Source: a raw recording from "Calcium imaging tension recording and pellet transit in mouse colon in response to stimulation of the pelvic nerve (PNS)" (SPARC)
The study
The authors stimulate the pelvic nerve of excised adult mouse colon and record calcium, tension and pellet transit to learn how this nerve affects colonic motility. The colon is flushed of its contents and perfused with oxygenated Krebs-Ringer solution at 35 degrees.

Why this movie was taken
It is one of many recordings of middle colon, made separately in interstitial cells of Cajal (ICC), cholinergic neurons and nitrergic neurons to compare calcium and movement responses. Here GCaMP6f is in Kit-positive ICC (grey, brighter when calcium rises); the ICC class and tissue layer are not stated. The file name suggests a 20x objective and a female mouse. Stimulation is 20 Hz for 10 s; its onset is not clearly given and no label marks it. Single widefield view, gamma 0.8, one contrast throughout. Each of the 479 frames is the mean of 5, about 0.25 s apart, for about 120 s if 0.05 in the file name means seconds per raw frame. Scale is uncertain. Faster events are blurred by averaging; movement, focus shifts and bleaching are uncorrected and can also change brightness.

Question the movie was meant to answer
Do calcium signals in Kit-positive cells, or the position of the tissue, change during the recording with pelvic nerve stimulation, and if so when and where?

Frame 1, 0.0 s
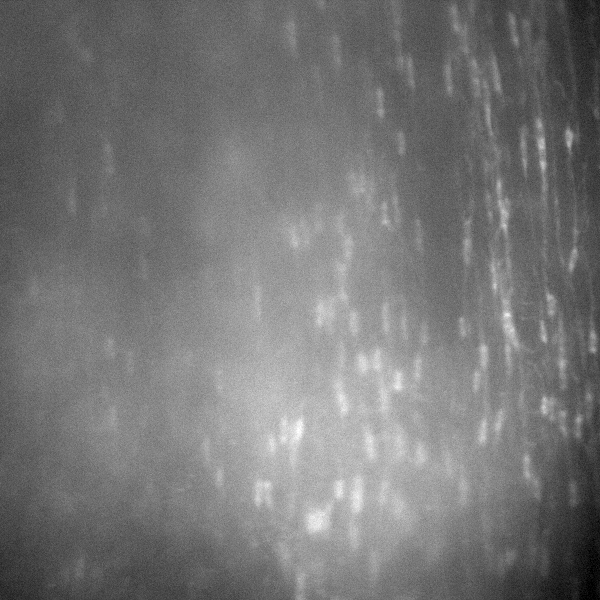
Interstitial cells of Cajal (ICC) link the enteric nerves to the smooth muscle of the colon wall, and some of them also act as pacemakers. The Kit-positive cells here are mostly slender and aligned along one axis, some joined end to end by thin processes, as expected of ICC running parallel to muscle fibres. They could be intramuscular ICC or the ICC that line the submucosal face of the circular muscle; the layer is not stated, and networks at other depths may add to the diffuse glow. One compact, blocky bright body among them could be overlapping cells, a differently shaped ICC, or possibly another Kit-expressing cell such as a mast cell.

From other work, calcium rises in ICC open the chloride channel ANO1, and the resulting depolarisation spreads through gap junctions to muscle. Submucosal ICC of mouse colon do this rhythmically, with calcium waves at about 15 per minute that pace the adjacent muscle (PMC7806270). Cholinergic input tends to raise ICC calcium, whereas nitric oxide suppresses it. Pelvic nerve stimulation should reach ICC largely through enteric neurons, so it could excite, inhibit or do both in sequence.

At present many cell bodies and processes are visible, sharpest along one flank and blurred or absent elsewhere. The wall may curve through the focal plane, or only some cells may have raised calcium. A single frame cannot separate active calcium release from resting fluorescence, expression or focus, nor show whether the muscle is contracting, so this is only the reference state.

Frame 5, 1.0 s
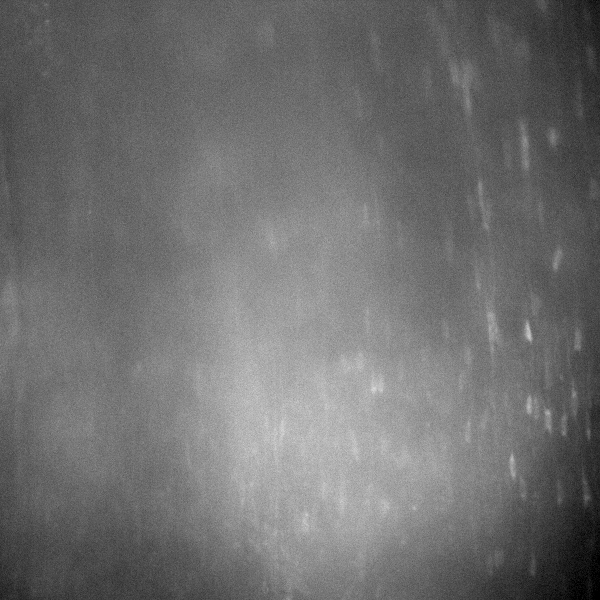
The colon wall is moving, and the ICC ride with it. Cells across the field shift together, sideways to their long axes, by two to three cell widths. Nearly all of this happens in the first 0.5-0.8 s, after which lateral movement nearly stops. Muscle shortening along these ICC should mainly draw them along their length, so the sideways shift may come from muscle in the other layer or from passive movement of the whole wall; neither is established.

Meanwhile many ICC fade, those in the middle of the field before those along the flank that was sharp at the start, where several spindle-shaped bodies are still bright. Fine processes blur out at the same time, so the wall may be moving through the focal plane. A fade that runs from the centre toward one flank would also fit calcium falling behind a wave that is leaving the field, and this interval cannot tell the two apart. Without a stimulus mark the movement cannot be assigned to the pelvic nerve.

The compact bright body now looks small and elongated, so its blocky outline was probably at least partly blur, which weakens the mast-cell suggestion.

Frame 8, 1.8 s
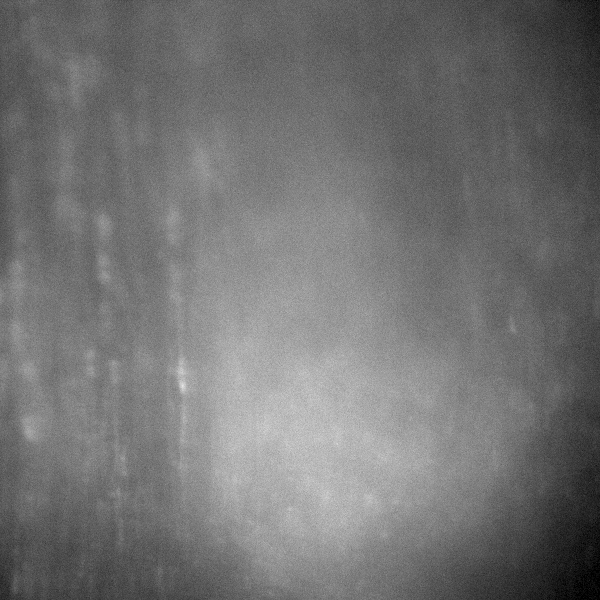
One group of ICC has gone dim while another lights up on the opposite side of the wall, and the tissue itself has moved little. ICC on both flanks drift the same way, sideways to their long axes and away from the previously sharp flank, by two to three cell widths, so the near-stop at the last note was only a pause. The previously sharp flank loses its ICC mainly after 1.3 s, while rows of cells along the opposite flank become visible, most clearly by 1.8 s.

This exchange could mean that a curved or tilted wall is rolling through the focal plane. It is also what a calcium wave leaving across one flank would look like as the next enters at the other, and the small drift makes that reading at least as likely.

The newly visible ICC form parallel strings of bodies joined by thin processes, as on the other flank. One body brightens most between 1.5 and 1.8 s while its process sharpens too; calcium release, refocusing or both could do this. The faded flank gives no evidence of nerve-driven inhibition, and neither the drift nor the exchange has an established link to the stimulus.

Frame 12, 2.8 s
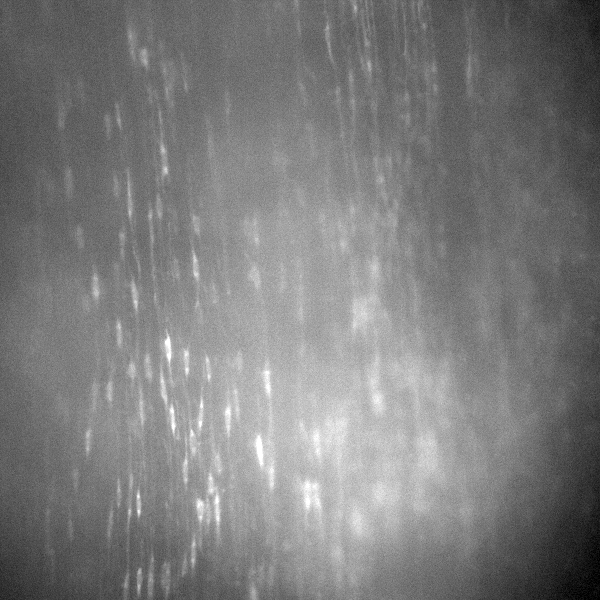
A brightening sweeps into the field from the flank that had just lit up, and the colon wall lurches in the same direction. Fluorescence summed over broad strips of tissue peaks near the entry flank at about 2.0-2.3 s and in the middle of the field by 2.5-3.0 s. Refocusing sharpens cells but should not by itself raise the total light from a strip this much, roughly 15-25%, so rising ICC calcium probably contributes, although tissue moving into view adds to it. Many spindle-shaped ICC and fine processes are sharp by 2.8 s, so the wall has slowed and part of it is in focus too.

The lurch carries the ICC at least ten cell widths sideways, toward the flank that was sharp at the start, so the earlier drift has reversed. The cells smear most around 2.0 s, then slow steadily and are nearly still by 2.8 s. There is little shift along their axes. Cells on the entry flank travel slightly farther than those in the middle, which hints at modest local shortening across the ICC, although a change of tilt would look the same.

The body that brightened before 1.8 s can be followed to its new position and is now one bright cell among many, as expected if a whole population is lighting in turn. A contraction paced by such a wave could pull the wall this way, but so could recoil or muscle elsewhere; the nerve's role remains unknown.

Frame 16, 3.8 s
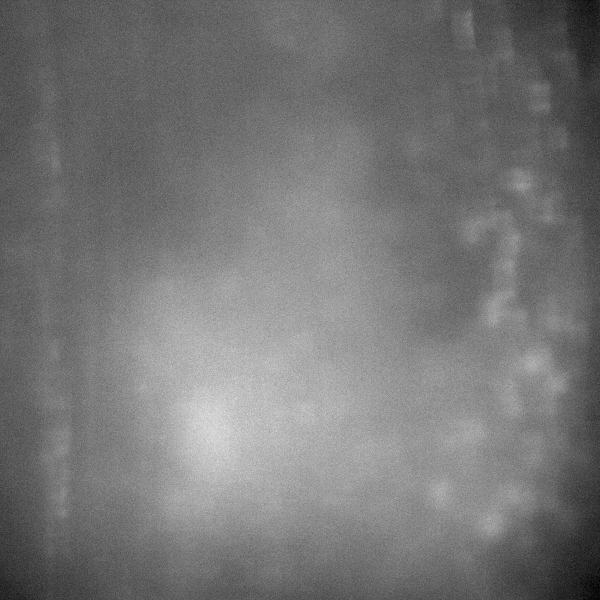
The colon wall lurches again in the same direction as before, toward the flank that was sharp at the start, so this is a second step and not a return. It is almost still until 3.0 s, then jumps, fastest around 3.3 s, and is slowing but still creeping the same way at 3.8 s. The ICC have moved perhaps 15 cell widths, again sideways to their long axes with almost no shift along them. Two steps separated by a pause could come from two pulls of muscle, or from a wall that is held and then released.

The brightening also reaches that far flank, where fluorescence peaks at about 3.5-3.8 s, roughly 1.5 s after it rose on the opposite side. The ICC there are the only ones still clearly visible, as broad patches without fine processes, while those the brightening has already passed have faded. This orderly crossing fits a calcium wave running through the ICC network, although loss of focus and the moving tissue blur the picture. The hazy glow in the middle is probably out-of-focus fluorescence.

The brightening had already crossed the centre before this second jump. That order fits work in which ICC calcium precedes muscle activation and displacement (PMC7806270), but one cycle does not show cause. Nothing here marks the nerve stimulus.

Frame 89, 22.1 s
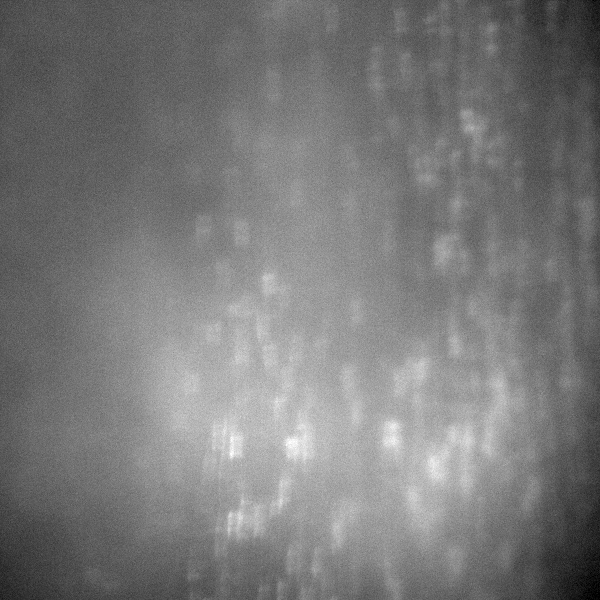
The colon wall is still jerking back and forth, and the ICC still brighten in sequence across it, without a visible lasting change of state since 3.8 s. In the latest cycle fluorescence rises first near one flank at about 20.1-20.8 s, in the middle at about 21.3 s and at the far flank by 22.3 s, a crossing of roughly 2 s. The strings of ICC that sharpen on the first flank and the cells that appear in the centre afterwards follow the same order. Focus and movement contribute, but a recurring crossing in one direction is better explained by calcium waves in the ICC network than by refocusing alone. Their spacing of 3-4 s lies within the range of pacemaker waves in submucosal ICC of mouse colon (PMC7806270).

The sideways motion is less regular than the brightening: two separate jumps in the same direction, near 19.5 and 20.8 s, fall within this one cycle. In published work from middle colon of Kit-GCaMP6f mice, ICC transients coincide with small phasic movements that persist when nerves are blocked (PMC11937701), so this motion is probably at least partly myogenic.

During the slowest phase, around 18.8-19.3 s, central ICC keep their spacing, so there is little sign of local shortening. A compact bright body resolves there into several slender cells, favouring overlapping ICC for such shapes over a mast cell. In that published protocol the pelvic nerve train begins 30 s into the video; if it applies here, this is still unstimulated activity.

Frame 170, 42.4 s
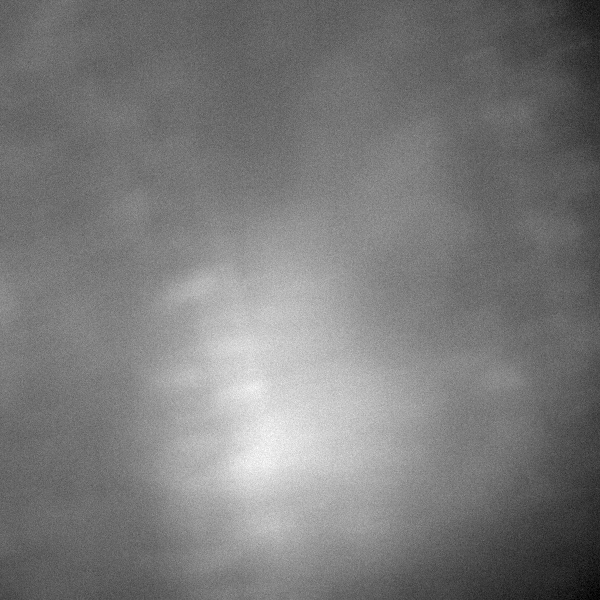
The colon wall has made one very large, slow excursion, quite unlike the earlier jerks, and the whole field has brightened before and during it. From about 30 s the tissue glows more strongly: overall fluorescence climbs by about a quarter, with a first peak near 34 s, when the centre is intense enough to saturate, and a second near 39.5 s. The ICC are at their most blurred then, so refocusing cannot account for the rise. Raised ICC calcium would explain it, and tissue bunching up under the objective could add to it.

From about 35.3 s the wall slides steadily sideways to the long axes of the ICC, covering most of the field's width by 39.4 s and bringing new tissue into view. It then reverses, and by 42.4 s it has come back by roughly half a field. It also shifts along the ICC axis, first one way until about 35.7 s and then back, so more than one muscle layer may be pulling. The interval between brightenings stretches to about 6 s.

A strong contraction of the colon would fit this better than passive drift, though no tension is recorded. In published work on this preparation, 10 s of pelvic nerve stimulation is given 30 s into each video and evokes a neurogenic contraction lasting about 40 s, while ICC-paced phasic movements are much smaller (PMC11937701). If that timing applies here, the brightening and the excursion fall during and just after the train. That makes a nerve response likely but not proven, since such contractions also occur spontaneously.

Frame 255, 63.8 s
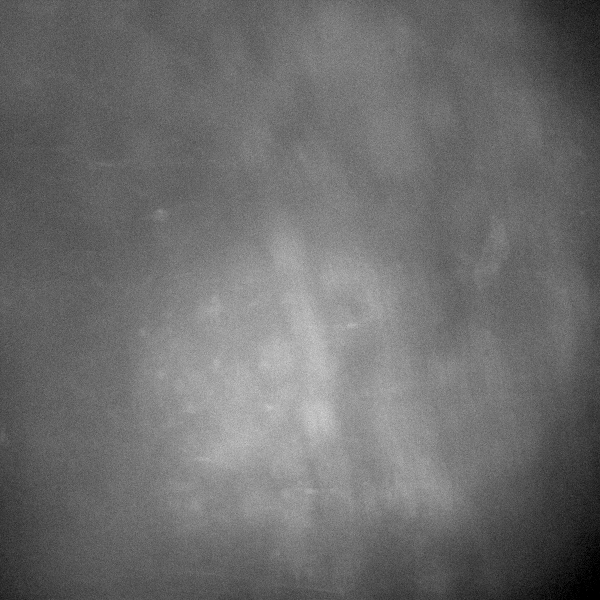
Calcium waves run through the ICC network while the colon wall lies almost still. After 42.4 s the wall kept travelling, ever more slowly, by nearly another field width, and came to rest at about 54 s; between 54 and 62 s it hardly moves sideways. In this calm the blurred ICC bands light up in strict order from one flank to the other, centre peaks coming at 52.5, 56.0, 59.7 and 63.5 s, and each crossing takes about 1.5 s. Local fluorescence rises by 10-25% while nearby features stay put, so neither lateral motion nor refocusing explains it. The waves come about every 3.7 s, close to the 15 per minute reported for submucosal ICC of mouse colon (PMC7806270).

The latest wave does the same. The bands are largely faded from 61.0 to 62.3 s, appear at one flank, and then in the centre and beyond by 63.8 s; what looks like bands moving inward is mostly successive ICC lighting up, although the wall has also begun to slide again after 62 s. As each wave enters, the tissue is tugged a few cell widths along the ICC axis, as contraction of muscle parallel to these cells would do.

Fine, sharp processes lie nearly at right angles to the bands, so they may be Kit-positive ICC at another depth. The long quiet pause after a large movement resembles the limited movement described during a held neurogenic contraction (PMC11937701), but tension is not shown. The field is dimmer than at 42.4 s; bleaching and the change of tissue could explain this, and it does not show inhibition, since the waves continue.

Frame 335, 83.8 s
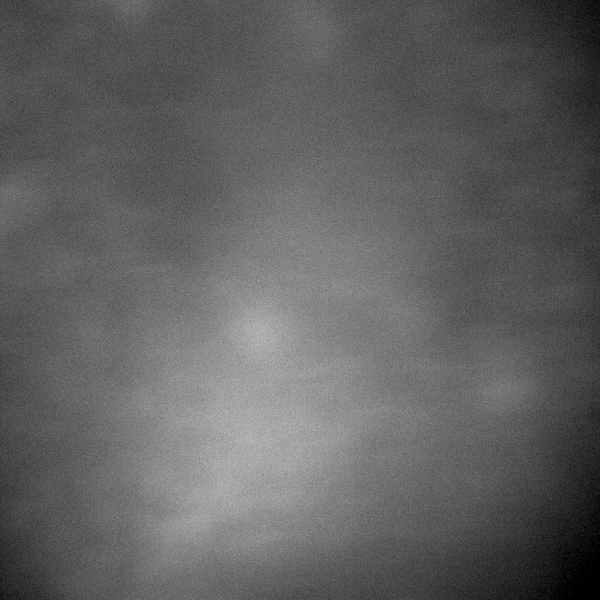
The ICC network still carries a calcium wave about every 4 s, and the colon wall has returned toward its earlier position. The waves became hard to see in blurred tissue around 65-71 s, but sharp parallel strings of ICC reappeared from about 72 s, so the displacement was at least partly reversible. Muscle relaxing after a sustained contraction would fit, but so would passive drift.

In the latest cycle the strings on one flank brighten first, at about 80.1-80.8 s, then the central ICC at about 81.6 s, and the strings on the other flank are brightest at 81.6-82.3 s. The central cells dim while the far flank is still bright, as they should behind a passing wave. Fine, oblique processes show in the centre by 82.3 s, so the plane of focus has shifted as well, and Kit-positive cells at two levels remain plausible.

The wall drifts one way until about 82 s, pauses, then lurches back the other way through many cell widths, smearing the cells to the end of the interval. This lurch follows the wave's passage, which fits muscle contraction triggered through the ICC, although the order alone does not prove it. Earlier sideways turns came about 6 s apart, at 72.6 and 78.6 s, so the swing no longer keeps time with the waves one for one. Nothing in this cycle distinguishes a lingering nerve response from the intrinsic rhythm.

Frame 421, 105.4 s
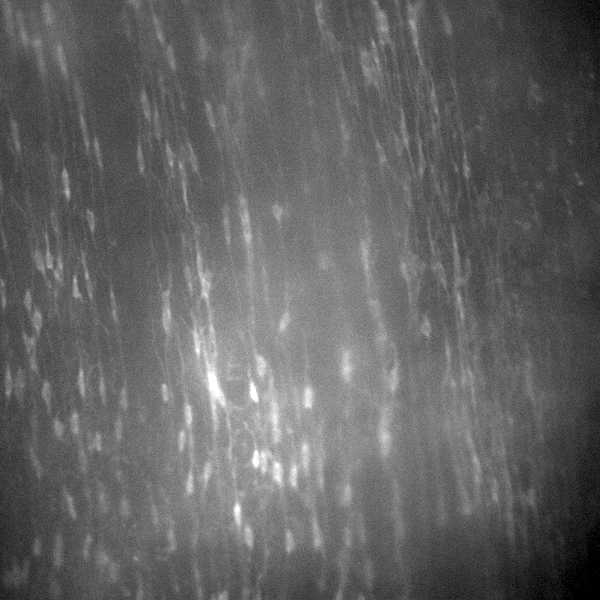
Calcium waves now sweep plainly through the in-focus ICC. Twice between 88 and 95 s, while the wall shifts only slightly, cells light up in sequence: one flank at about 88.5 s, the centre at 89.4 s and the far flank at 90.5 s, then again at 92.6, 93.1 and 94.4 s. Fine processes appear first, then cell bodies, and each group fades in place as the next brightens, so the hazy phases between waves are largely ICC at low calcium.

The latest cycle repeats this. After the quiet phase around 103 s, ICC brighten on one flank at about 104.4 s and in the centre at about 105 s, and the far flank is still rising at 105.4 s. Regional fluorescence climbs by 15-30%, more than a wall merely passing through focus should produce, although focus changes too: the same bodies look blurred at 101.7 s and crisp now. The brightest ICC and a nearby arc of bodies can be matched before and after the quiet phase with nearly the same spacing, so there is little net local shortening between them.

The waves keep an interval of about 4 s, matching pacemaker activity in submucosal ICC (PMC7806270). The sideways motion does not keep that beat: the wall made a large, slow swing that turned near 98.4 s and has since drifted back, by only about a twelfth of the field over this cycle. Neither the calmer motion nor the clearer waves can be tied to the pelvic nerve; focus on a more favourable part of the wall may be why the waves are so visible.

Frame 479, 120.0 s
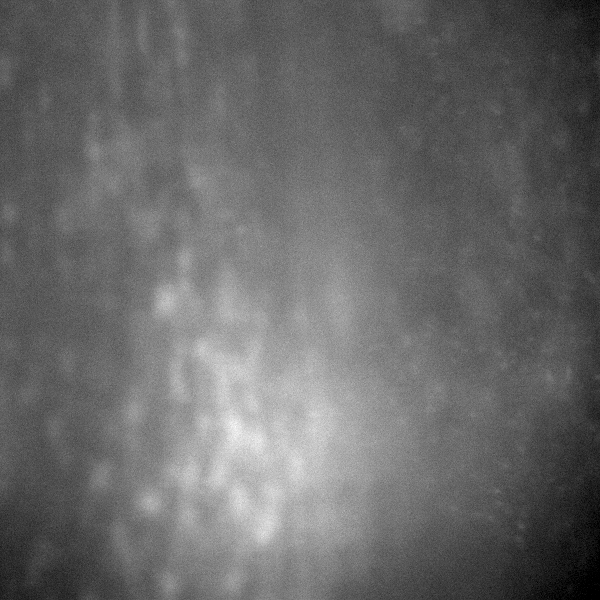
The ICC network is still carrying calcium waves about every 4 s when the recording ends, so the pacemaker rhythm has not stopped. Waves crossed the centre at about 109, 113 and 117 s, each from the same flank to the other, and the next is already under way: its entry flank is brightest at about 118.7-119 s and the central ICC are lighting up at 120.0 s. The central haze from about 118.0 to 119.5 s is therefore largely the quiet gap between two waves, although the wall has also changed depth or tilt, since the returning cells are blurred.

From 116.2 to 117.2 s, as a wave passes, central ICC move several cell widths sideways and about as far along their axes. Movement along the axis is what shortening of muscle parallel to these ICC should cause. Their spacing narrows slightly at most, which blur could explain, so local shortening remains unproven. The wall reaches a sideways turn at about 117 s and then drifts back slowly.

Unlike the wave near 105 s, this one never shows sharp ICC across the whole width. The waves and the continuing movement fit ICC pacing muscle. Whether the pelvic nerve changes their rate, strength or direction cannot be read here; movement-corrected signals and a stimulus mark would be needed.

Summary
ICC lie between enteric nerves and smooth muscle and also pace the muscle. In other work, their calcium rises activate ANO1 and depolarise it; cholinergic input tends to promote this and nitric oxide to suppress it. Here the slender, aligned Kit-positive ICC brighten in recurring waves that cross the field from one flank to the other in about 1.5-2 s, every 4 s or so. The waves are tangled with movement and focus early on, but clear while the wall is nearly still at 54-62 s and 88-95 s, and they continue to the end. The wall first jerks to and fro. Its first two lurches, near 2 and 3.3 s, go the same way, with the return starting only after 4 s. From about 30 s the field brightens by about a quarter, peaking near 34 and 39.5 s. Between 35 and 39 s the wall slides sideways across most of a field width, reverses, drifts the other way until 54 s, rests, and returns from about 62 s, with sharp ICC strings back by 72 s. The field then dims below its starting level, which bleaching and the change of tissue could explain.

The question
Yes, both change. Position changes throughout, and the outstanding event is the excursion from about 35 s, several times larger than the usual swings. Calcium signals change rhythmically: ICC on one flank, in the centre and on the other flank light up in order while features stay in place, which focus alone does not explain. A field-wide brightening at 30-42 s, when the ICC are most blurred, is probably also partly calcium, though tissue bunching could add to it.

No mark shows the stimulus. In a published protocol for this preparation, the train is given 30 s into 2-min videos and evokes a contraction lasting about 40 s (PMC11937701). If that holds here, the brightening and excursion are probably the response to pelvic nerve stimulation. Two of three other Kit recordings examined also make a large displacement starting at about 33 s, which supports this; none was unstimulated. The waves are present before and after, so the rhythm itself does not depend on the train.

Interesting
First, the waves, about 15 per minute, match submucosal ICC pacemaker activity in mouse colon (PMC7806270), and the phasic movements of this preparation persist in tetrodotoxin (PMC11937701). I am confident of the waves, less of the layer. Confocal stacks with layer labels, and an ANO1 blocker, would test both.

Second, the sideways swing does not simply follow the waves: after 70 s its turns come several seconds apart, irregularly, while brightenings keep near 4 s. Tugs along the ICC axis do arrive with the waves at 54-62 s. Perhaps circular muscle follows this network while the sideways motion reflects the other layer or distant pulls. Confidence is moderate for the mismatch, low for the cause. Calcium imaging in both muscle layers would test it.

Third, waves are seen every 3-4 s soon after the great excursion, but the interval stretches to about 6 s during it. Nerve input may briefly disturb the pacemaker, or blur may hide a wave. Confidence is low. A calcium-insensitive reference fluorophore, synchronised tension and unstimulated controls would separate these.

